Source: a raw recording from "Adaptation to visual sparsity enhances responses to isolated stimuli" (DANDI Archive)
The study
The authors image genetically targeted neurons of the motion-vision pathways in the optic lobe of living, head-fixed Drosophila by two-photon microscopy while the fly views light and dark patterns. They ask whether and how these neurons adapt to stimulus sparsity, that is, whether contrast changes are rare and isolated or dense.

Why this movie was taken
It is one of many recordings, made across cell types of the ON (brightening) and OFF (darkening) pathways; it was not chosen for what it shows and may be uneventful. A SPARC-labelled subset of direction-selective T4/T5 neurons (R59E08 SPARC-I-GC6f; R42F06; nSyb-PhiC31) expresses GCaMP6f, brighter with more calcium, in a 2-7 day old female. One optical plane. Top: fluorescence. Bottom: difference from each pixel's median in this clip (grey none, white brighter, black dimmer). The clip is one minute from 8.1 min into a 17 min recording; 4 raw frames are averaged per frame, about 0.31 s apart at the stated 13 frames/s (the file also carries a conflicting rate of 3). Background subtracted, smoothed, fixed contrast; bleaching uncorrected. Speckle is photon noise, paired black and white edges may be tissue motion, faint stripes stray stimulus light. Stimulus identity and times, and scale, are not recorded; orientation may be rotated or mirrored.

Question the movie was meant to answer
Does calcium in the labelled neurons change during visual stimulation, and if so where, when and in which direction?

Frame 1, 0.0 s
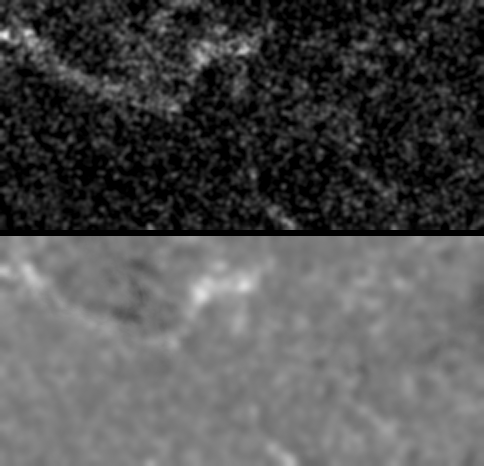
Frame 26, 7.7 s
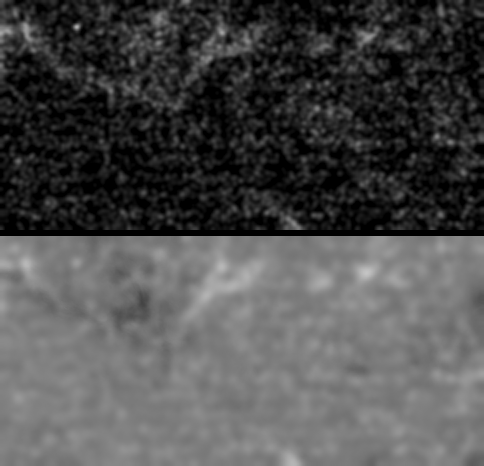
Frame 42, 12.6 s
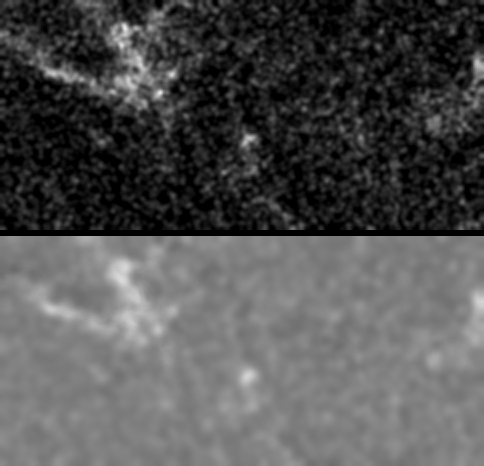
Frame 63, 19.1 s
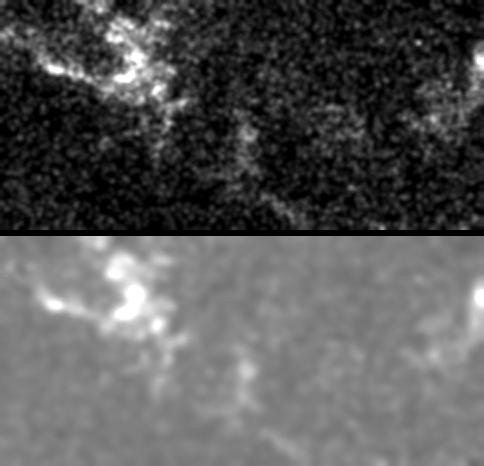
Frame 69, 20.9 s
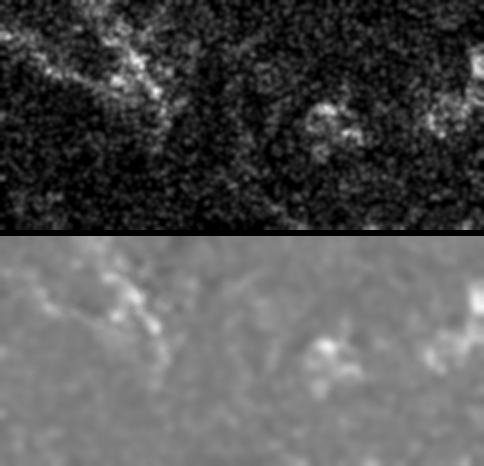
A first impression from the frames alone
Two T4/T5 ensembles take turns, with opposite sweep directions, and the switch does not follow brain position. Seen: cluster and strip pulse inward (far corner to cluster) at 0-7.7 s and 51.4-57.8 s. Junction, ring and far edge pulse outward at about 12-39 s, when the cluster is absent. The brain shifts at about 10-12.6 s and back near 48 s, yet the arbor goes quiet at 40.3-41.2 s and the cluster strip flashes weakly at 42.5-43.1 s, both before the return shift. Lateral position alone therefore does not decide which ensemble is visible. Known: T4/T5 subtypes prefer different directions and project to separate lobula plate layers. Inference: the stimulus direction or position may have changed, recruiting a different subtype or a different part of the retinotopic map, or the two groups may be mutually opponent.

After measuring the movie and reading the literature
Two motion-cell groups alternate with opposite activity order
In one living fly, two separate sets of motion-sensing nerve processes lit up in alternating blocks, with activity tending to travel one way across the image in one set and the other way in the other, most simply because the moving pattern shown to the fly changed.

What cannot be tested comes first: there is no stimulus log, no directional tuning for any region, no layer identity and no depth marker. The alternation is therefore seen; its cause is inferred.

T4 and T5 cells report local motion. Their subtypes prefer different directions, project to different layers and keep a map of visual space (PMC5582866; PMC8769539). The first reader saw two groups of processes take turns, with pulses running in opposite directions, and argued that brain position does not explain it.

The alternation is clear in this recording. The cluster never crosses threshold in the 28 s when the arbor is continuously active. Activation maps of the two cluster blocks match (r=0.79) and do not resemble the arbor block (r about -0.02 to -0.21). It is not fully exclusive: the band varies with both groups.

Order is opposite on average. In cluster blocks the far corner leads in 8 of 10 cluster peaks, and an isolated event at 42.2-42.8 s runs inward from rest. In the arbor block the ring lags the arbor, and the far edge the ring, by about 0.6 s (p=0.0005 and 0.01). Event by event this is uneven: 7 of 8 for ring to edge, but only 7 of 12 for arbor to ring, and the direct arbor-to-edge test fails (p=0.24). The lags survive without registration. The joint inward test was chosen after single-epoch tests were not significant.

Position alone does not set which group is lit. The cluster is silent at 8.3-9.7 s before the main shift; the arbor stops at 41 s and the cluster flashes at 42.8 s while the tissue remains displaced. The arbor's onset, however, coincides with the beginning of the shift, so that edge is not evidence. A small depth change remains possible.

The likeliest cause is a change of stimulus direction or axis recruiting another direction-tuned subset (about 65%). A different visual-field region or folded anatomy is the main rival (about 20%). Mutual opponency is unsupported: no dip below rest, and both groups fall silent together.

One of two other T4/T5 movies shows a block switch, without demonstrable opposite order; two of two Mi1 and L5 movies show none, though stimuli may differ.

Four-frame averaging limits timing to 0.31 s but cannot create opposite orders. The source paper's full text was not found; its abstract does not report this. Direction-dependent regions are already published, so this is an example of known organisation.

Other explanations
1. Depth or lateral motion swaps visible structures. FOR: a real 6 px shift; the arbor onset roughly coincides with its start; quiet images match less across positions (0.62-0.76) than within (0.80-0.88), although two quiet periods at the same position also match only 0.70. A small axial change is not excluded. AGAINST: arbor offset, cluster offset and the 42.8 s flash occur without the corresponding move; cluster brightness is uncorrelated with frame displacement within blocks (|r|<=0.10). Sole cause about 5%; modifier of amplitude about 40%.
2. Same direction, different visual-field region, or folded anatomy (axon versus dendrite, different neuropil). FOR: neuropil and screen position unknown. AGAINST: the groups span overlapping image columns with opposite order. About 20%.
3. Mutual inhibition. FOR: near-exclusive activity. AGAINST: no dip below rest, and both groups are silent together at 8.5-9.6, 41-42 and 43.5-47 s. As cause about 3%; dim baseline could hide inhibition.
4. Aliasing of quasi-periodic pulses at 0.31 s sampling. FOR: 2 of 10 inward and 4 of 12 arbor-ring pairings go the wrong way. AGAINST: the 42.2-42.8 s sweep and the first sweep of the 51 s block start from rest and run inward. The outward group has no such isolated sweep from arbor to edge. Inward about 5%; outward about 12%.
5. Processing. Four-frame averaging limits timing to 0.31 s, so lags of 0.62 s are only two frames, but averaging cannot create opposite orders. Median subtraction affects only the lower panel; I measured the upper one. The one-minute excerpt cuts the first and perhaps the last block. Single-plane imaging cannot separate fibres that leave the plane.

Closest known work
Nearest: PMC8769539 (passages read). T4/T5 terminals imaged with GCaMP6f; subtypes tuned to different directions lie in separate lobula plate layers, are retinotopic and cover overlapping visual space. Same: direction decides which terminals respond in a retinotopic map. Differs: logged edges and tuning vectors. Left as new: only an unlogged single-recording example in which two groups alternate with opposite travelling order.
PMC5047565 (passages read): cardinal directions activate distinct regions of the lobula plate in T4/T5 (R42F06). Differs: gratings, no travelling lag in the passages read.
PMC5582866 (passages read): layer-to-direction assignments and inhibition of adjacent-layer tangential cells. Differs: apparent-motion steps.
PMC12488493 (passages read): anatomical T4 direction maps and retinotopy. Differs: no calcium sweeps.
PMC10522332 (passages read): T4/T5 respond for the full duration of preferred-direction gratings. Differs: averaged single-type responses.
PMC8371135 (passages read): not informative here.
PMC10103069 (passages read): retinal muscles track visual motion. Bears only on the tissue shift; no such displacement in the passages read.

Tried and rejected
Pure motion as the cause (timing dissociations). Mutual opponency (no dip, joint silences). Single-epoch peak-lag tests of inward order were not significant (p=0.11-0.46); the joint test that was significant was chosen afterwards, so event counts and unregistered lags were added. My earlier reading that arbor onset clearly precedes the shift was dropped. A single stimulus frequency was not found (peaks 0.35-0.76 Hz). Opposite order in rec_16123820: lags mostly 0-0.3 s, inconclusive.

